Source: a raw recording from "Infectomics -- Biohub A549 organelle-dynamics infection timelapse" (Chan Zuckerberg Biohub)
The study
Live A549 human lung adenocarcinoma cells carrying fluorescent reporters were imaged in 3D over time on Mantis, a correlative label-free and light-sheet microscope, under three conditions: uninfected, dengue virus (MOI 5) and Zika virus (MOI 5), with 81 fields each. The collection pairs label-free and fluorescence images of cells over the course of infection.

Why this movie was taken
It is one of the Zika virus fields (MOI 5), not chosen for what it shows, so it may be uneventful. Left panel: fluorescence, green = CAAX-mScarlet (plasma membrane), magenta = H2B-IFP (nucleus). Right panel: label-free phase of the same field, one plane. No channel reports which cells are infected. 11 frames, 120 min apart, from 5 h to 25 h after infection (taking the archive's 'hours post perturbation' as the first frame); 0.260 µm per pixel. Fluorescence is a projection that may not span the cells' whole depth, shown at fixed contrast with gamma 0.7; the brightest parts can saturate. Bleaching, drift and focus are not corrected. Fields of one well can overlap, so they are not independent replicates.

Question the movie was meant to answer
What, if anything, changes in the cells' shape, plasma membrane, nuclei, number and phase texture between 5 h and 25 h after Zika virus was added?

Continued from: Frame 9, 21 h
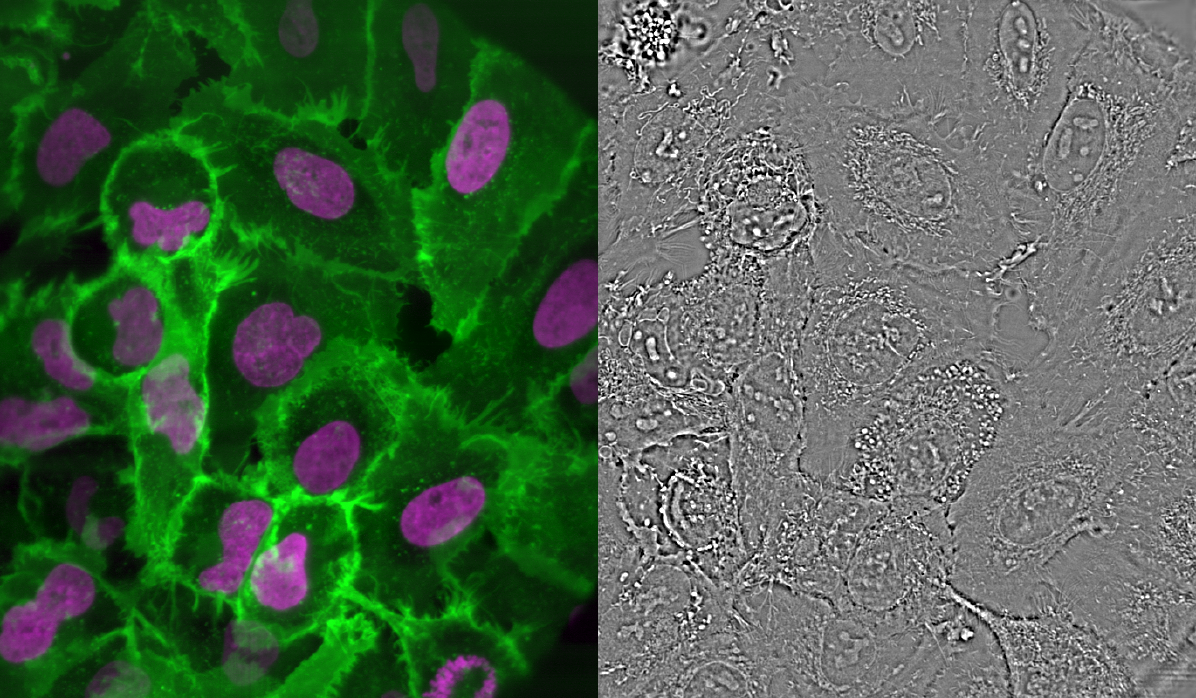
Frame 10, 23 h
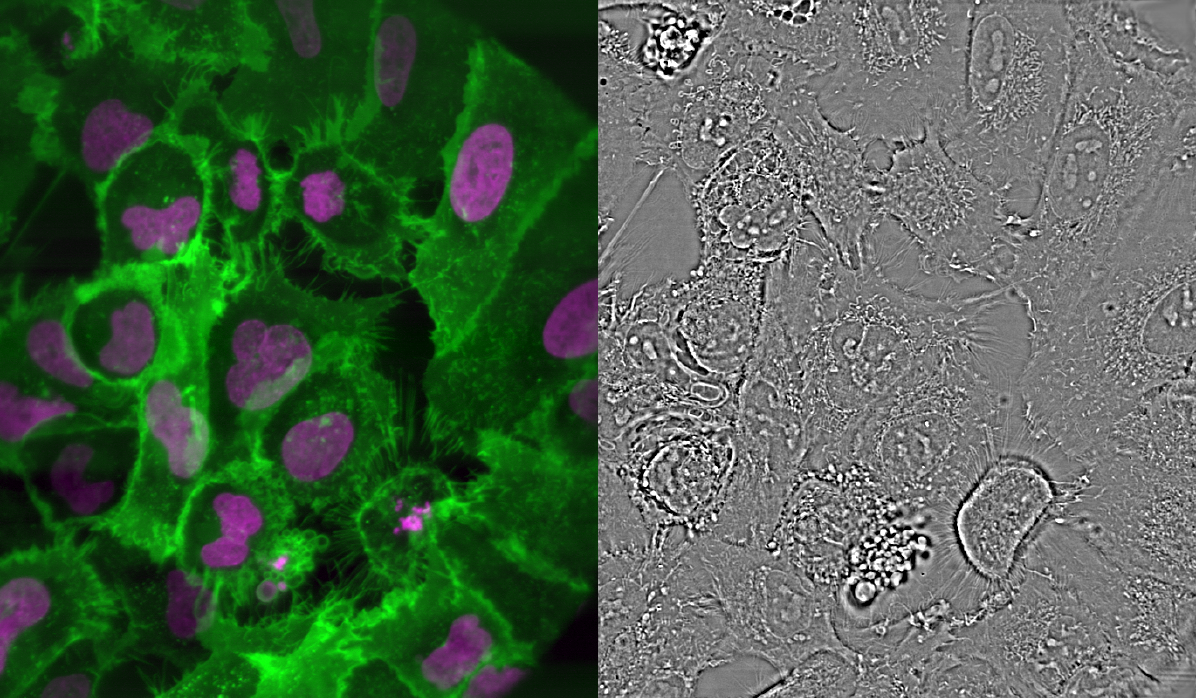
Division and death now occur side by side. The right-hand cell of the lower pair has very probably died by apoptosis: its nucleus has been replaced by bright H2B remnants within a cluster of CAAX-outlined blebs. Its neighbour keeps an intact, bilobed nucleus, but its body has tightened and filled with coarse vesicles. Zika could have triggered this, but infection status is unknown.

To the right, a flat interphase cell has rounded up on radiating retraction fibres, with clumped, scattered chromatin. Its smooth, bleb-free body favours prometaphase with unaligned chromosomes over death. Near the top, two smaller nuclei in separate cells replace one oval nucleus, very probably daughters of a division completed between frames; together they carry about as much H2B signal as that nucleus did. Two nuclei at the lower edge likewise favour mitosis for the serrated nucleus.

As these cells round and shrink, the gap right of centre more than doubles, to roughly 320 µm², and retraction fibres span it again. The nucleus above the lower granular cell, bilobed until now, has gained further lobes. The compact left-edge cell keeps one dim, bent nucleus, and the notched-nucleus cell remains contracted. The lower granular cell has spread and its coarse granules are no longer prominent, through dispersal or leaving the phase plane.

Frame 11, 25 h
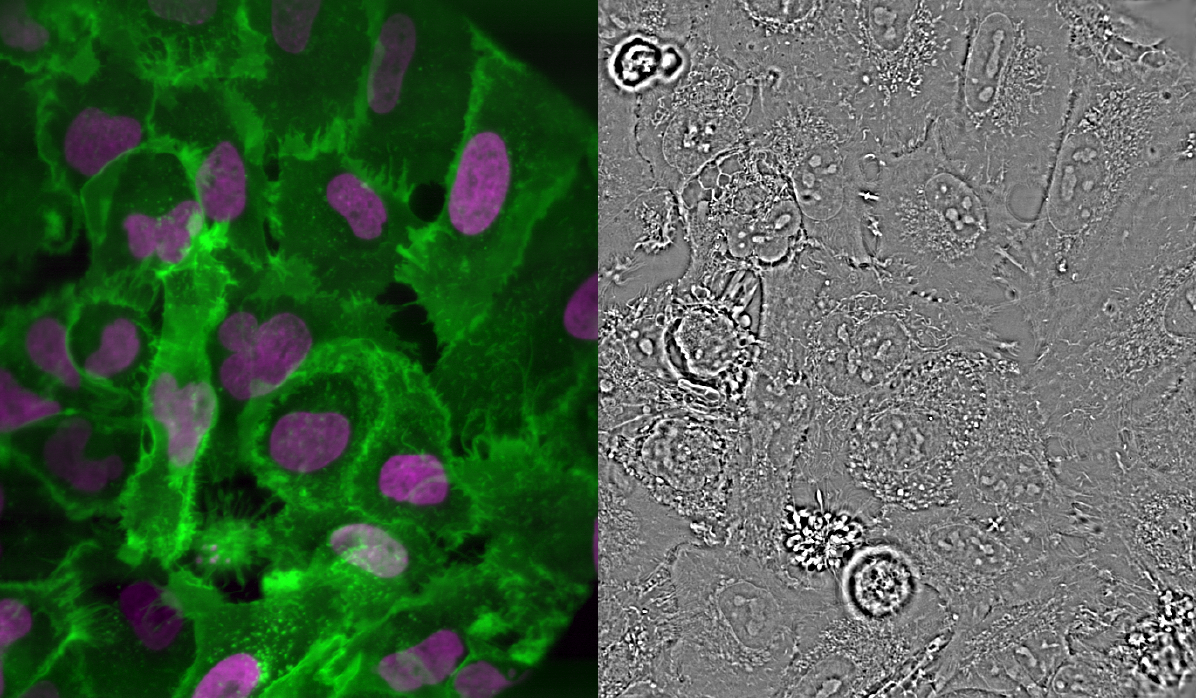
Division and death both advance over this last interval. The cell in suspected prometaphase has very probably divided: two compact, H2B-bright interphase nuclei sit in spread cytoplasm on either side of where its scattered chromatin lay. The two smaller nuclei near the top have enlarged and moved apart within flattened cells with clear nucleoli, as expected for early G1 daughters. Re-spreading has also closed most of the gap beside them.

The surviving cell of the lower pair has probably died too. Its bilobed nucleus is gone, and at its site a shrunken, spiky CAAX mass on retraction fibres holds small H2B fragments, fitting apoptosis. The round refractile body beside it, where the blebbed remains lay, is probably the earlier corpse. The upper-left remnant has condensed, and another refractile clump appears at lower right, its origin unseen.

The notched-nucleus cell is at last relaxing, with a weaker CAAX ring and large vacuole-like compartments. Vacuolation from swollen ER is known in Zika infection [PMC6971992], but stress could also cause it. The former upper granular cell is now tightly rounded and sharply refractile, its nucleus intact but indented. The lower granular cell's coarse granules are plain again around its nucleus, so they had not been consumed. By 25 h, damage is patchy in a largely adherent, cycling sheet; attributing it to virus needs an infection marker.

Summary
These A549 cells form a sheet by balancing adhesion, contraction and crawling, and that balance largely held from 5 to 25 h. Gaps opened on retraction fibres and closed again as lamellae spread, while nuclei were bent and released by neighbours, traction and crowded organelles. Two granule-packed cells were already present at 5 h. The lower one contracted and re-spread repeatedly without dying; its granules dropped out of view at 23 h but were plain again at 25 h. The upper one lost its prominent granules and stayed rounded inside a CAAX ring from 13 h.

Division continued: a probable metaphase at 13 h was followed by two nuclei at 15 h, and further daughter pairs appeared at 23–25 h. Probable death came late. A cell at the upper-left corner collapsed by 21 h, and two adjacent cells followed at 23 and 25 h, leaving blebbed or shrunken remains with H2B fragments. The notched-nucleus cell contracted by 17 h, held its CAAX ring through 23 h, and then relaxed with large vacuole-like compartments. Damage therefore stayed patchy within a living, cycling sheet.

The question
The movie answers this partly. Shape and CAAX borders changed continually, mostly reversibly (5–15 h), with sustained rounding in a few cells from 13–17 h. Most nuclei stayed in interphase, but some became deeply indented (15–25 h) and three cells probably died (21–25 h). Vacuole-like compartments were obvious in one cell at 25 h. Nuclei in view rose modestly, from about 20 to just over 25, through at least four probable divisions, few deaths and cells crossing the field edge. H2B dimming may be bleaching.

Three uninfected fields from another well put this in context. They also show divisions, lobed nuclei, changing edges, gradually coarser phase texture and even a ringed, rounded cell, so none of these is specific to Zika. Large, strongly refractile bodies differ: all three Zika fields examined have them at 25 h (about 280–1,020 µm² per field, including some living rounded cells), and none of the controls does. Late death and extreme rounding are thus the best candidates for a viral effect. The comparison is one well against one, and without an infection marker no single cell's fate can be attributed to Zika.

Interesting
1. The notched-nucleus cell's nucleus stays indented beside granules from 15 h, and the left-edge nucleus is C-shaped. In other A549 cultures, Zika replication vesicles gather on one side of the nucleus in about 80% of infected cells by 24 h, inside a vimentin cage [PMC13288479]. The timing fits, but the cause here is a guess, since similar bending reversed and uninfected fields also contain lobed nuclei. Another nucleus, already bilobed at 5 h, gained lobes by 23 h. Test by staining NS3 or dsRNA, ER and vimentin in the same cells, alongside uninfected ones.

2. The upper granular cell can be followed into the round, CAAX-ringed body at the left, pressed against a neighbour's crescent-shaped nucleus (13–25 h). A crescent outer nucleus is typical of cell-in-cell invasion, or entosis [PMC10907354], but rounding beneath a neighbour looks the same in projection. A similar ring in an uninfected field suggests virus is not required. Test with the full 3D stack, two-colour cell mixing and ROCK inhibition.

3. The lower cell's granules disperse and repack as it changes shape, vanish at 23 h and return by 25 h. Zika reduces lipid droplets in hepatoma cells [PMC9667116], but the return argues for a change of focus or height here, not consumption. Test with live BODIPY and LysoTracker, then viral antigen staining.

